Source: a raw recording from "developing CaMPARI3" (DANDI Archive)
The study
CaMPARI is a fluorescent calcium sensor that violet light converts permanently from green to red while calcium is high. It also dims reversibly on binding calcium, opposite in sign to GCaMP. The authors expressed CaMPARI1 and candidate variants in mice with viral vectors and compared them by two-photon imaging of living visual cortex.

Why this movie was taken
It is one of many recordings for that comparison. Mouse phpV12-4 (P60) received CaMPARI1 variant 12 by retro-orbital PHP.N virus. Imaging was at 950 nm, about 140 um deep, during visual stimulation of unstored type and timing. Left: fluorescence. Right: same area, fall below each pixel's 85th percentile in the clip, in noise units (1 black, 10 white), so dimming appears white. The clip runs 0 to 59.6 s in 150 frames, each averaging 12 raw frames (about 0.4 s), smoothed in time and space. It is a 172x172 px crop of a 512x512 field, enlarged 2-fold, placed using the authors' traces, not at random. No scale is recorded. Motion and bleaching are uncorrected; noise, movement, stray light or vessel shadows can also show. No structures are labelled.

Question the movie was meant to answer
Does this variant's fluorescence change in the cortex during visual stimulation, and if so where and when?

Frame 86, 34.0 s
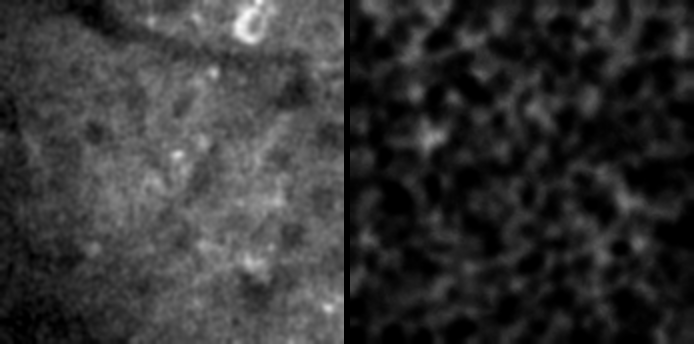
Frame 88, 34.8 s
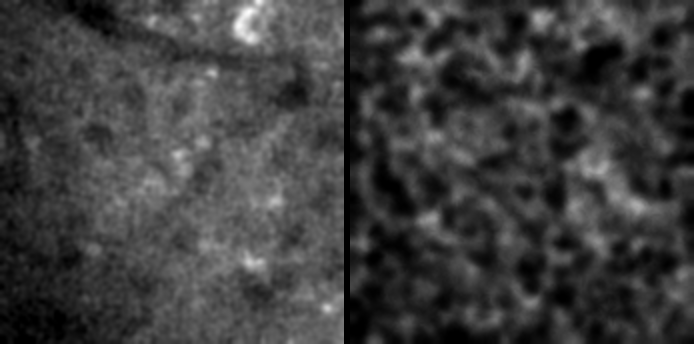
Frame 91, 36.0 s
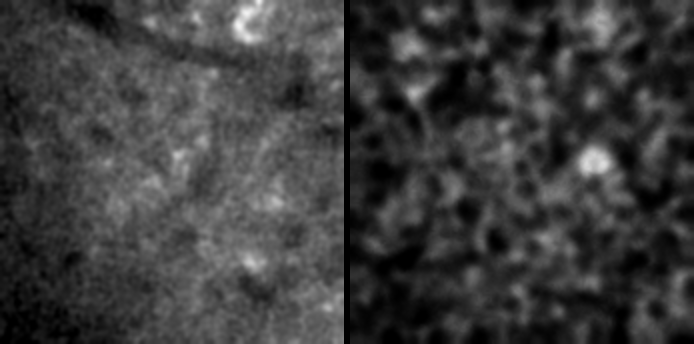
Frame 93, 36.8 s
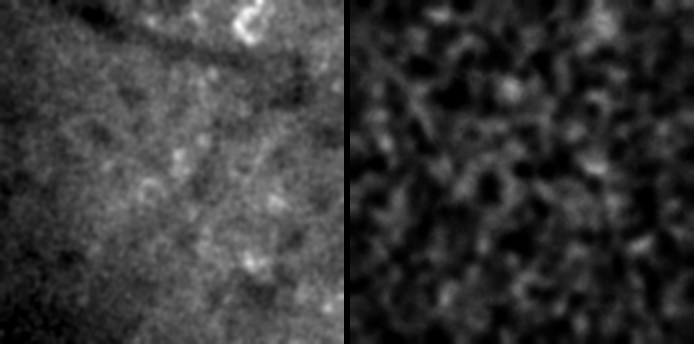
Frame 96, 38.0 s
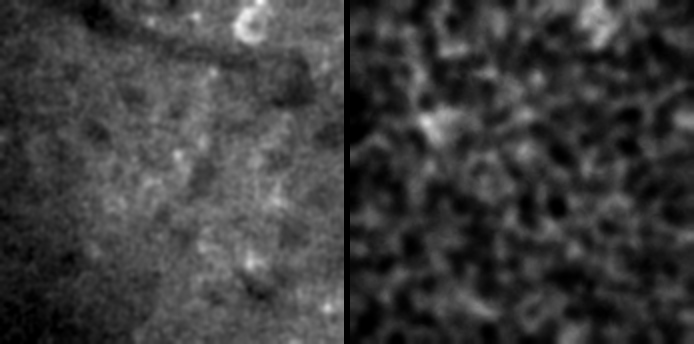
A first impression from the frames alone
One barely visible cell dims briefly as a closed ring and recovers, the only soma-shaped event in the clip. Seen: a faint ring at 34.8 s becomes a strong closed ring with a weaker centre at 35.6 s, a filled disc at 36.0 s and a small remnant by 36.8 to 37.2 s. No other sampled frame shows a closed ring of this contrast. Established: the sensor dims on calcium binding, and a nuclear-excluded sensor gives a ring. Inference: one neuron fired a short burst and variant 12 reported it in a cell that anatomy alone would hardly have selected. Choosing cells by resting brightness could therefore miss the best responders.

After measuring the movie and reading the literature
One faint neuron briefly dims, as expected
During the movie one faintly outlined brain cell darkened for about one and a half seconds and recovered relative to its surroundings, most likely because it became active, since this sensor is built to dim when calcium rises; the whole field dimmed slightly at the same moment and the cause was not tested directly.

What cannot be tested comes first: there is no stimulus log, calcium-insensitive channel, unaveraged data or axial reference, so calcium is inferred as the cause, not shown.

What is seen is one event in one cell. A soma-sized ring with a dimmer centre is present at rest. About 36 s into the clip it falls 6-7% relative to its surround, stays below half-depth for about 1.6 s, and recovers relative to that surround. The fall has the ring's shape, and in a scan of the whole clip at this site the anatomical match is strongest at frames 89-90. Its right-panel contrast is the largest in the clip. In 4 of 5 other movies one soma-sized reversible dip was also found. A calcium rise is the likeliest reading, about 80%.

Several measurements weaken that confidence. Plain disk filters find rises as large as this fall, and a second site falls as far. One of 528 other sites matches its own anatomy equally well in the same frames, and this site shows a weaker match at frame 37. The field made its largest drop of the clip, about 3%, at the same moment and stayed low. My first focus test proved insensitive to imposed blur; a better measure, fine-structure gain, was normal at the event, and blur up to 5 px cannot produce the dip, but a real change of plane is not excluded.

Processing matters too. Twelve-frame averaging and 0.4-s smoothing blur the time course, so kinetics and ring-to-disc order are unreliable. The 3-px smoothing and per-pixel baseline shape the right panel, and slow bleaching affects its baseline, but the ring-shaped fall is also present in the left-panel intensities, smoothed by 1 px and not referred to that baseline. The excerpt was placed around a strong dip in the authors' traces, so having a strong event in it says nothing about frequency.

The nuclear delay (p = 0.26) and an early process (within noise) are not supported. Nor is the reader's wider claim: the cell is brighter than about 94% of sites, and in 4 of 5 clear events the responder stood out well from its surround. A spike burst was not tested.

The nearest paper, PMC9871923, already describes reversible dimming of single V1 neurons with CaMPARI1 at 950 nm. What remains is one more example, with variant 12.

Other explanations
1) Axial movement removing the soma from focus: about 10%. For: the cell nearly vanishes and the field dims. My first focus test was weak: the correlation outside the cell (0.929-0.934 in frames 88-92) does not fall when frames are deliberately blurred by 0.7-2 px, so its constancy is no evidence. Fine-structure gain does respond to blur (1.5 px lowers 0.98 to 0.87) and reads 0.975-0.989 at frames 88-92, within 1 SD of the mean 0.995 (SD 0.022), but falls to about 0.93 at frame 100, after the cell has recovered. Isotropic blur even of 5 px lowers the cell ratio only to 1.061, not 1.021. A true change of plane was not modelled. 2) Field-wide neuropil, blood or light change alone: about 5%. The field fell roughly 3% (blocks 1.4-5.5%) and stayed low, while the cell recovered relative to its surround. A common dimming would also give some anatomical match at other sites, mean r = -0.08. Cause of the field fall: cannot tell. 3) Noise or processing: about 5%; see the opposite-sign excursions. 4) A neighbouring process dimming before the soma: about -3% in frames 84-89, SD 1.5, reached again elsewhere (-3.2%), points hand-picked; not supported. 5) Nuclear lag: p = 0.26, not supported.

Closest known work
Nearest: PMC9871923 (opened, passages), CaMPARI1 against CaMPARI2: dynamic recording in mouse V1 at 950 nm, 30 frames/s, 512x512, about 300 um field; calls CaMPARI a negative indicator, its Fig. 4A caption describes example single-cell traces, and it reports negative V1 responses (median peak about -0.105 for CaMPARI1). Same: reversible dimming of single V1 neurons. Differs: CaMPARI1 by local AAV, semi-automatic segmentation; here variant 12 by PHP.N. Left as new: only that 1 cell with variant 12 does the same. PMC6202339 (opened, passages): CaMPARI2 in mouse visual cortex, photoconversion and indicator fluorescence; other protein. PMC10570384 (opened, passages): CaMPARI snapshots, PHP.N CaMPARI2 vector. PMC10213453 (opened, passages): intravenous PHP.eB jGCaMP7s in V1, no nuclear labelling; positive-going sensor. PMC7815594 (opened, passages): methods that miss negative deviations; a bias of sign, not of resting brightness.

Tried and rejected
Lateral registration, no effect, with a positive control that detects 0.2 px. Focus by fine-structure correlation: rejected as a test, since imposed blur does not lower it; gain kept as a partial test. Disk filters in three normalisations and both signs: size alone not unique. Anatomical match against other times (0 of 4608) and other sites in the event frames (1 of 528 as strong). Nuclear lag p = 0.26 and process lead within noise, both dropped. Principal components: nothing specific. Brightness against response, 4 of 5 events against the reader's rule. Literature searches on nuclear lag, inverse indicators and missed dim cells gave no closer match.

